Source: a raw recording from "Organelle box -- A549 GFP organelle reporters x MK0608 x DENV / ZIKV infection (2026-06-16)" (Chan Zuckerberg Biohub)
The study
Live human A549 lung adenocarcinoma cells carry one GFP organelle marker and one mCherry virus reporter. Wells are uninfected or given the virus matching the reporter, with MK-0608 (an inhibitor of viral genome replication) or its solvent DMSO. Fields were imaged in 3D every 6 h on a spinning-disk confocal.

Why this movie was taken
It is one of 16 fields of the Zika virus plus DMSO (vehicle) condition, to compare with uninfected and MK-0608 wells; it was not chosen for what it shows. Top left: GFP-G3BP1, a stress-granule marker (maximum projection, perhaps not the cells' whole depth). Top right: label-free phase, one plane. Bottom left: mCherry pAL17, a ZIKV translocation sensor; from general knowledge, such sensors are anchored in the endoplasmic reticulum and move into the nucleus once cut by the viral protease. Bottom right: merge, GFP green, mCherry magenta. 0.353 µm per pixel. Four frames, at 0, 6, 12 and 18 h after the first; filming began a few hours after virus was added, dose not given. Cells can move, divide or detach unseen between frames. Fluorescence is shown at gamma 0.7 and can saturate; bleaching, drift and focus are uncorrected. Fields may overlap.

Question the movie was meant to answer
Do the distributions of G3BP1 and of the Zika sensor change over 18 h in virus-exposed cells without the antiviral, and if so, in which cells and when?

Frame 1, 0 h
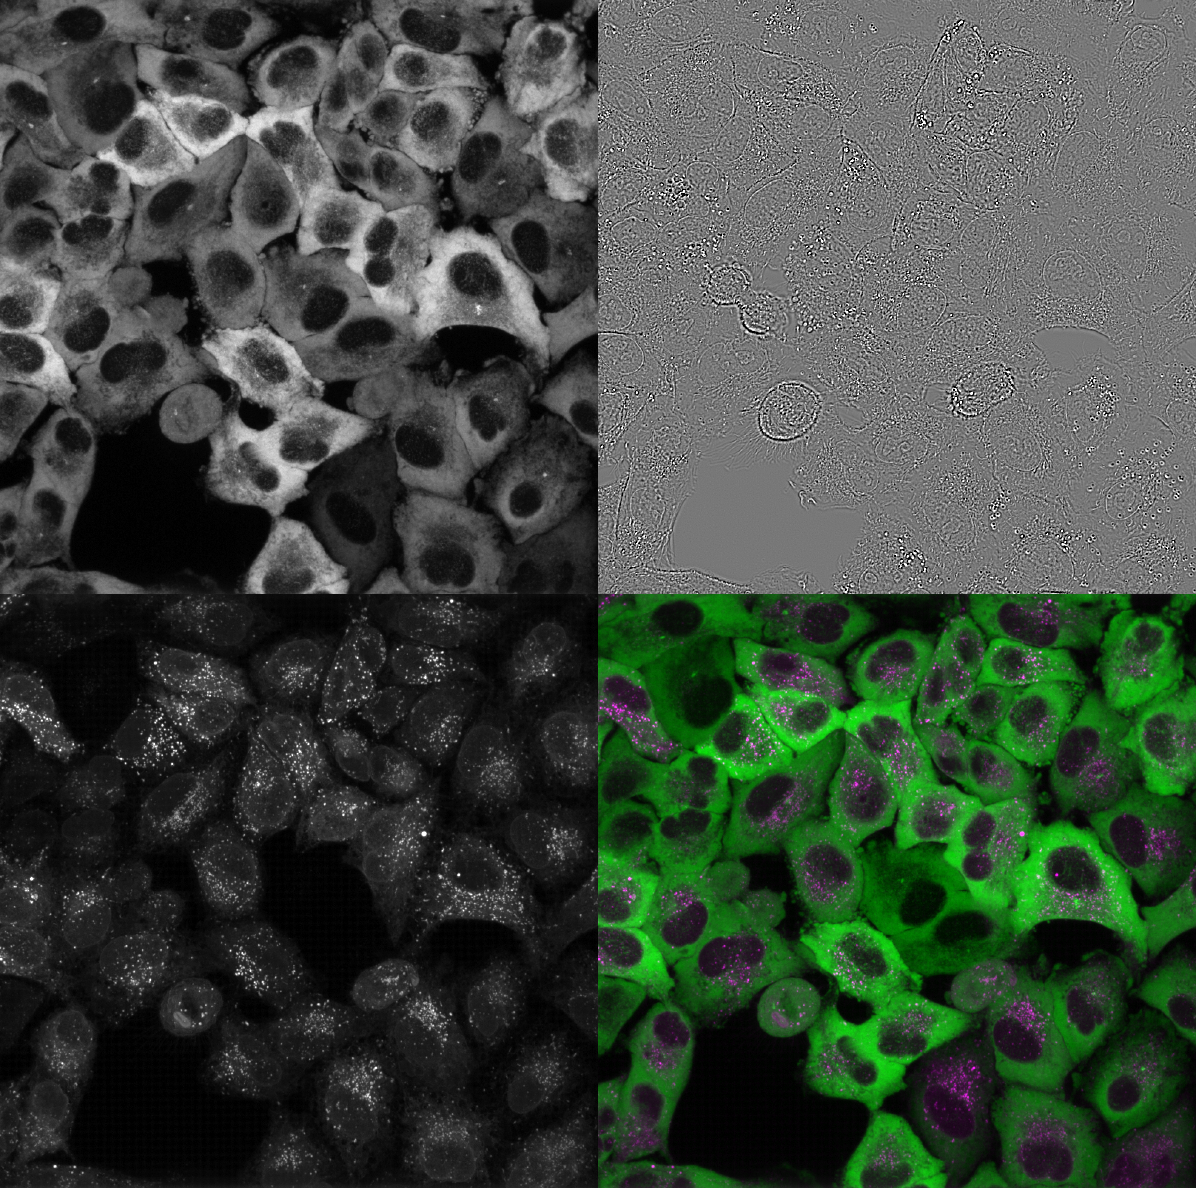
These A549 epithelial cells face two linked questions: has Zika begun making its proteins, and does the cell respond with stress granules? Zika's RNA is translated at the endoplasmic reticulum, where the viral protease cuts the polyprotein; the same cut should free the pAL17 sensor to enter the nucleus. G3BP1 is an RNA-binding protein that normally stays dissolved in the cytoplasm and condenses with stalled mRNAs when translation initiation is blocked, for example after PKR senses double-stranded RNA. In other studies Zika often suppresses these granules, so their absence would not rule out infection.

At this point the cells look largely unresponsive. G3BP1 is diffuse and excluded from nuclei, at levels that vary between neighbours; only a few cells hold small bright foci, such as the strongly expressing cell bordering a gap, too isolated to call a stress response. The sensor remains mostly cytoplasmic, with faint nuclear rims fitting ER anchoring and many puncta, possibly reporter accumulated in lysosomes. No nucleus clearly outshines its cytoplasm. Some cells, including an adjacent central pair, carry G3BP1 but almost no sensor, so they cannot report infection. The monolayer is nearly continuous; one rounded cell lacking a dark nucleus is probably in mitosis.

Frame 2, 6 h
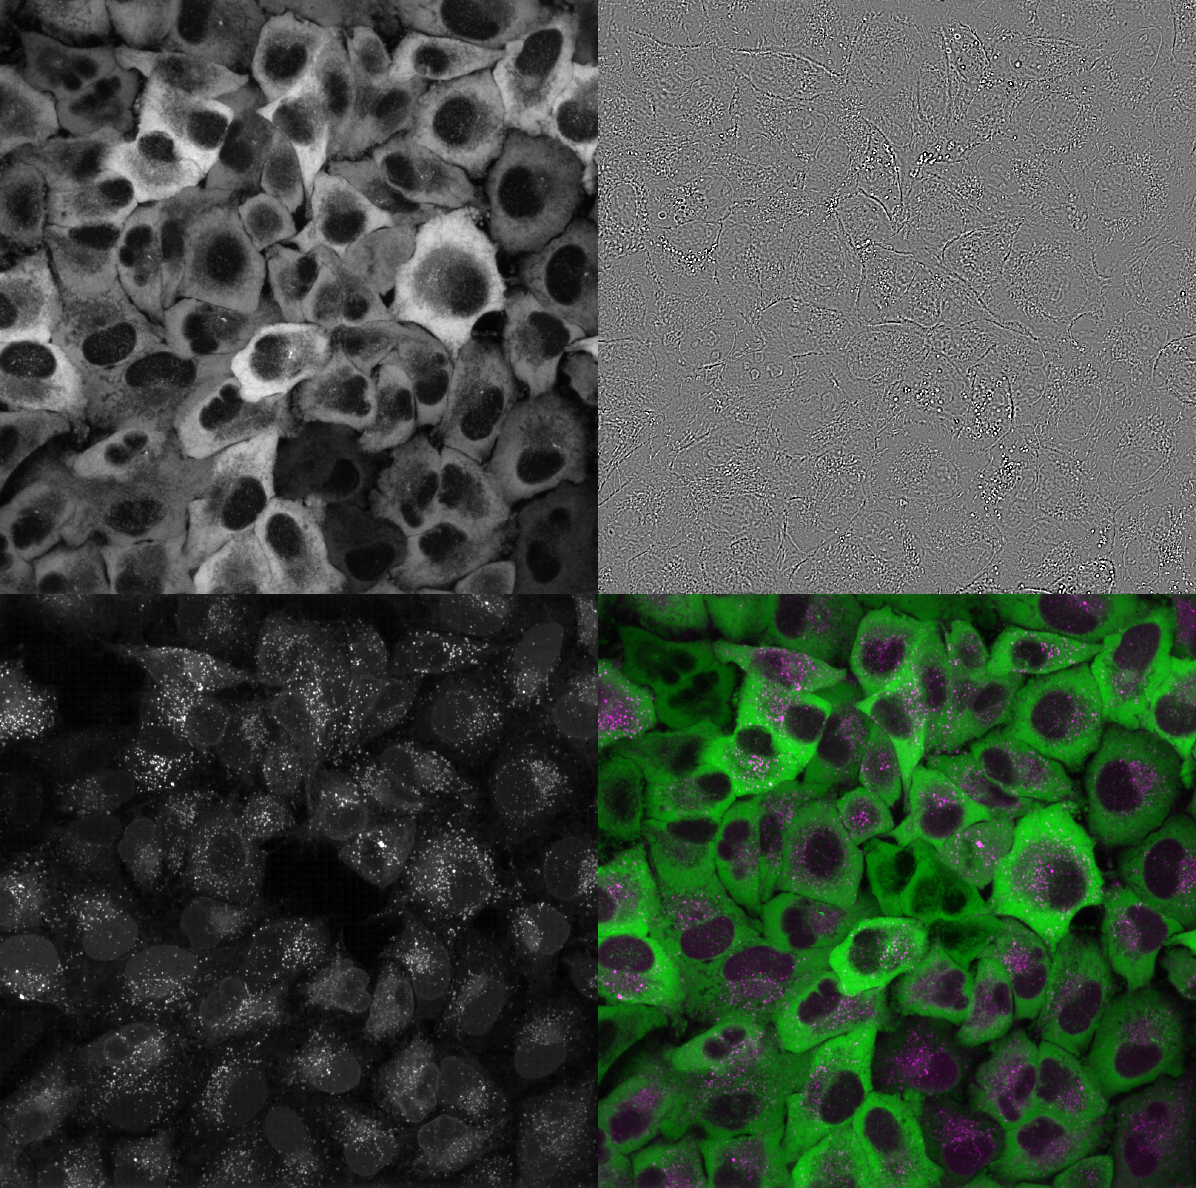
The first sign of Zika protease activity may be appearing: in several cells, including some along the left edge and one near the upper right corner, the sensor now fills the nucleus as a smooth disc brighter than the surrounding cytoplasm, where earlier nuclei showed mainly faint rims. Roughly a third of measurable nuclei now hold at least 1.5 times the cytoplasmic level, against about an eighth at 0 h and 3 to 13% in uninfected fields at this time. That fits cleaved reporter leaving the ER and entering the nucleus, but the shift is still tentative: another field of this same well shows no such rise yet. Puncta persist in most cells and also fill uninfected ones, so they do not report infection.

G3BP1 stays diffuse even where sensor-filled nuclei appear. A few cells hold small juxtanuclear foci, notably a bright central one, while the strongly expressing cell by the gap has lost its conspicuous cluster. Uninfected cells carry similar foci, so these are probably basal; there is no stress-granule response yet.

The epithelium remains healthy enough to spread and has closed its large gap. The sensor-poor central patch now contains several smaller cells, probably through unseen division.

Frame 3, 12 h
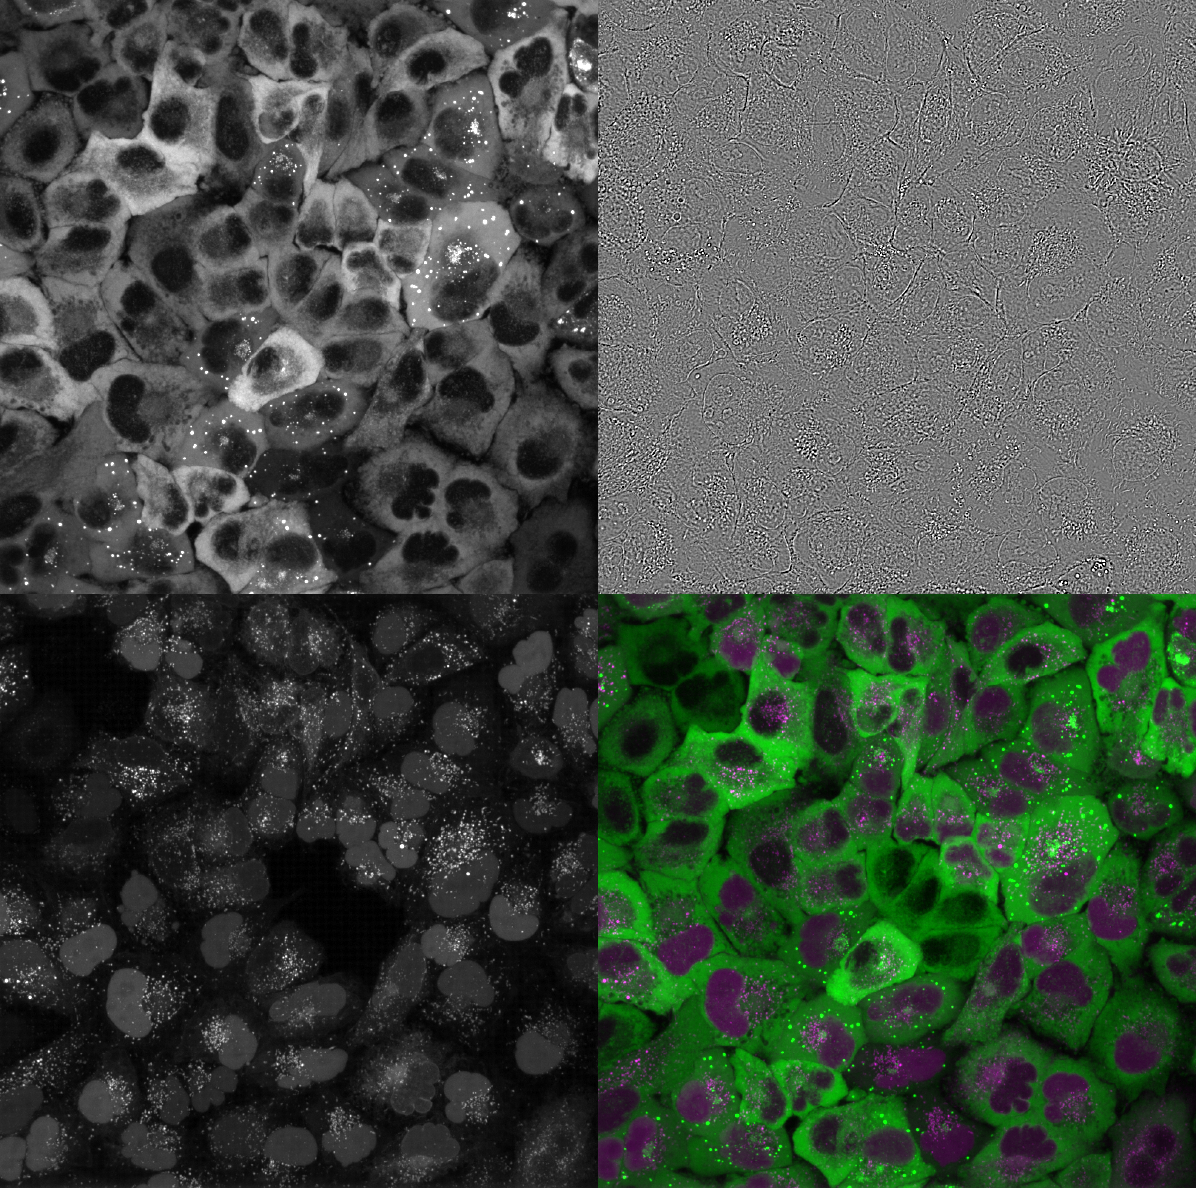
Zika protease activity is now widespread, and a subset of cells has condensed G3BP1. The sensor fills many nuclei as smooth discs clearly brighter than the cytoplasm, while the diffuse cytoplasmic sensor fades, as expected if reporter moves from ER to nucleus. About two thirds of measurable nuclei now exceed 1.5 times the cytoplasmic level, against at most 14% in uninfected fields, so basal cleavage or drift does not explain it. The sensor-poor central patch remains uninformative.

G3BP1 has condensed in roughly twenty cells, mainly toward the right and lower left. They carry round granules spread through the peripheral cytoplasm, plus a cluster of finer foci beside the nucleus; uninfected cells show no such pattern. Double-stranded viral RNA may have activated PKR, which in A549 cells drives Zika-induced eIF2α phosphorylation (PMC10653888), though ER stress through PERK is also possible. The bodies need not be classical stress granules: A549 cells can instead form round G3BP1 bodies when RNase L is activated (PMC7008361). The inner cluster may mark the perinuclear replication region.

Most granule-bearing cells that express sensor also show it in the nucleus, but many sensor-positive nuclei sit in cells whose G3BP1 is still diffuse. One such cell has a kidney-shaped nucleus curved around a rounded cytoplasmic zone, where a replication compartment could sit, although uninfected cells also have indented nuclei. Infected cells may differ in timing, or virus may suppress granules in some. The monolayer remains intact.

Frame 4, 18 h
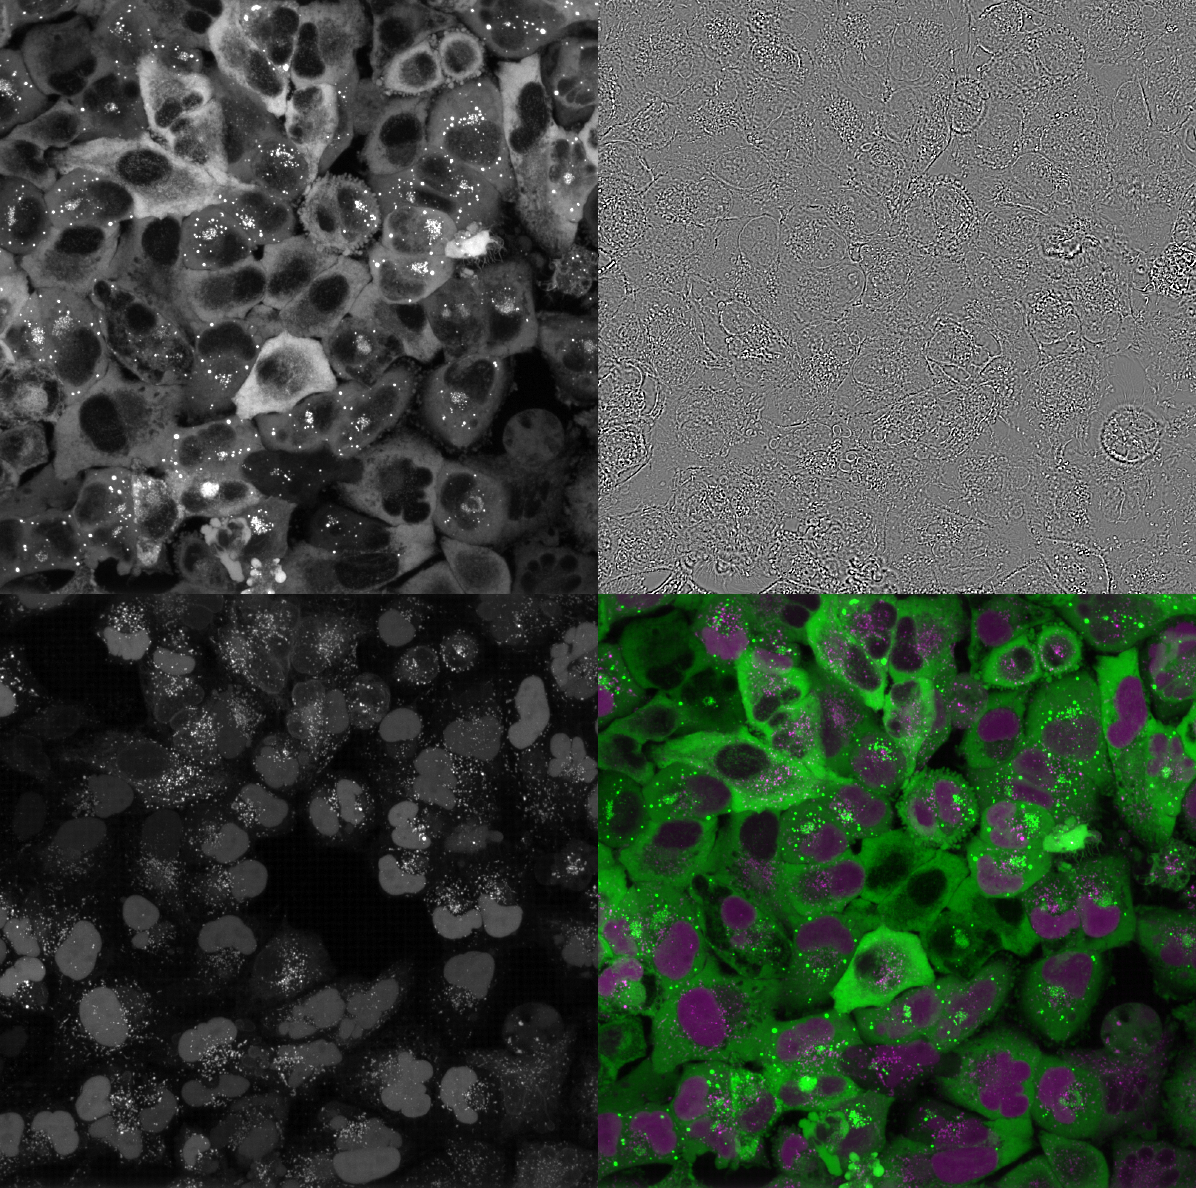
More than thirty cells now carry condensed G3BP1, and cell death has begun. The order can be followed in two cells at the lower right: both had sensor-filled nuclei but diffuse G3BP1 at 12 h, and both now carry granules and a juxtanuclear cluster. There, detectable protease activity preceded G3BP1 condensation, so timing explains part of the earlier mismatch. It may also explain the neighbour with a deeply lobed nucleus, which gained strong nuclear sensor only in this interval and still has diffuse G3BP1. It explains less well the cell whose nucleus was kidney-shaped at 12 h: its nuclear sensor was already strong then, yet its G3BP1 is still diffuse, as expected if virus suppresses granules or the sensing pathway stays inactive. Its nucleus is now closer to oval, so the indentation did not last.

A cell bordering the sensor-poor patch also has granules, probably an infection its sensor cannot report. The strongly expressing central cell lacks both nuclear sensor and granules.

The monolayer is breaking up: gaps open on the right and others bleb at the lower left. One shrunken cell on retraction fibres lies about where the most conspicuous granule-bearing cell stood, and is probably its remnant; a swollen sphere lies where a cell had nuclear sensor but diffuse G3BP1, so granules may not be required before death. Uninfected fields keep filling in over the same hours, so the damage goes with infection, though its mechanism is not shown.

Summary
Zika makes its proteins at the endoplasmic reticulum, where the viral protease should also cut the pAL17 sensor and let it enter the nucleus. The cell can respond by condensing G3BP1 with untranslated mRNAs into stress granules. At 0 h, G3BP1 was diffuse apart from isolated foci like those in uninfected cells, and the sensor was mainly cytoplasmic. By 6 h, some nuclei held more sensor than their cytoplasm, while G3BP1 stayed diffuse and the epithelium closed its large gap. By 12 h, about two thirds of measurable nuclei were clearly sensor-filled, and roughly twenty cells carried peripheral granules plus a juxtanuclear G3BP1 cluster. By 18 h, nuclear sensor was stronger, more than thirty cells had granules, and some cells were shrinking, blebbing or swelling as gaps opened. The simplest reading is that viral protein production came first, followed in a subset of cells by G3BP1 condensation, and then by damage in some, not necessarily through granules. Double-stranded RNA sensed by PKR is a likely trigger, but PKR, viral RNA and translation were not imaged; in A549 cells one study found Zika phosphorylated eIF2α through PKR without arresting translation (PMC10653888).

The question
Yes, both distributions change. Sensor entry into nuclei is tentative at 6 h, clear in many cells at 12 h and stronger at 18 h (median nucleus-to-cytoplasm ratio about 1.1, 1.2, 2.0 and 2.8 at the four times). G3BP1 condenses by 12 h and in more cells by 18 h. A second field of this well repeats both changes. Three uninfected fields, one with MK-0608, show neither: their median ratio stays near 1 and no granule-bearing cells appear. The changes therefore go with virus, not with drift or imaging. One virus field with MK-0608 still shows sensor entry at 12 and 18 h but far fewer granule-bearing cells, which hints that granules depend more on genome replication than sensor cleavage does; one sparser field cannot settle it. Most granule-bearing cells with usable sensor also show nuclear sensor, and two at the lower right gained nuclear sensor first. Many sensor-positive cells nevertheless keep diffuse G3BP1, sensor-poor cells cannot be classified, and the strongly expressing central cell shows neither change at 18 h. Each condition was checked in one well, or two for uninfected, and six-hour intervals leave onset times coarse.

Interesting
1. Granule-bearing cells hold G3BP1 in two places: round peripheral bodies and a finer juxtanuclear cluster. The cluster could be G3BP1 recruited to replication sites, as seen in Zika-infected Huh7 cells (PMC6613768), and the round bodies could be stress granules or RNase L-dependent bodies (PMC7008361). The pattern is clear, its meaning uncertain. Co-stain double-stranded RNA, NS3 and PABPC1, and repeat in PKR- and RNase L-knockout cells.

2. Cells with strong nuclear sensor differ in G3BP1 response; the cell with the kidney-shaped nucleus already had strong nuclear sensor at 12 h and still lacks granules at 18 h. Virus may suppress assembly there, or PKR may remain inactive. I am confident of the difference, not its cause. Stain phospho-eIF2α and viral RNA, and challenge cells with arsenite.

3. Some sensor-positive nuclei are kidney-shaped around a cytoplasmic zone, as if a replication compartment were indenting them. This is weak, because lobed and indented nuclei are common in uninfected cells and the clearest kidney-shaped nucleus was nearly oval six hours later. Image nuclei, ER and NS3 in 3D every 30 minutes, and compare with uninfected and MK-0608 wells.

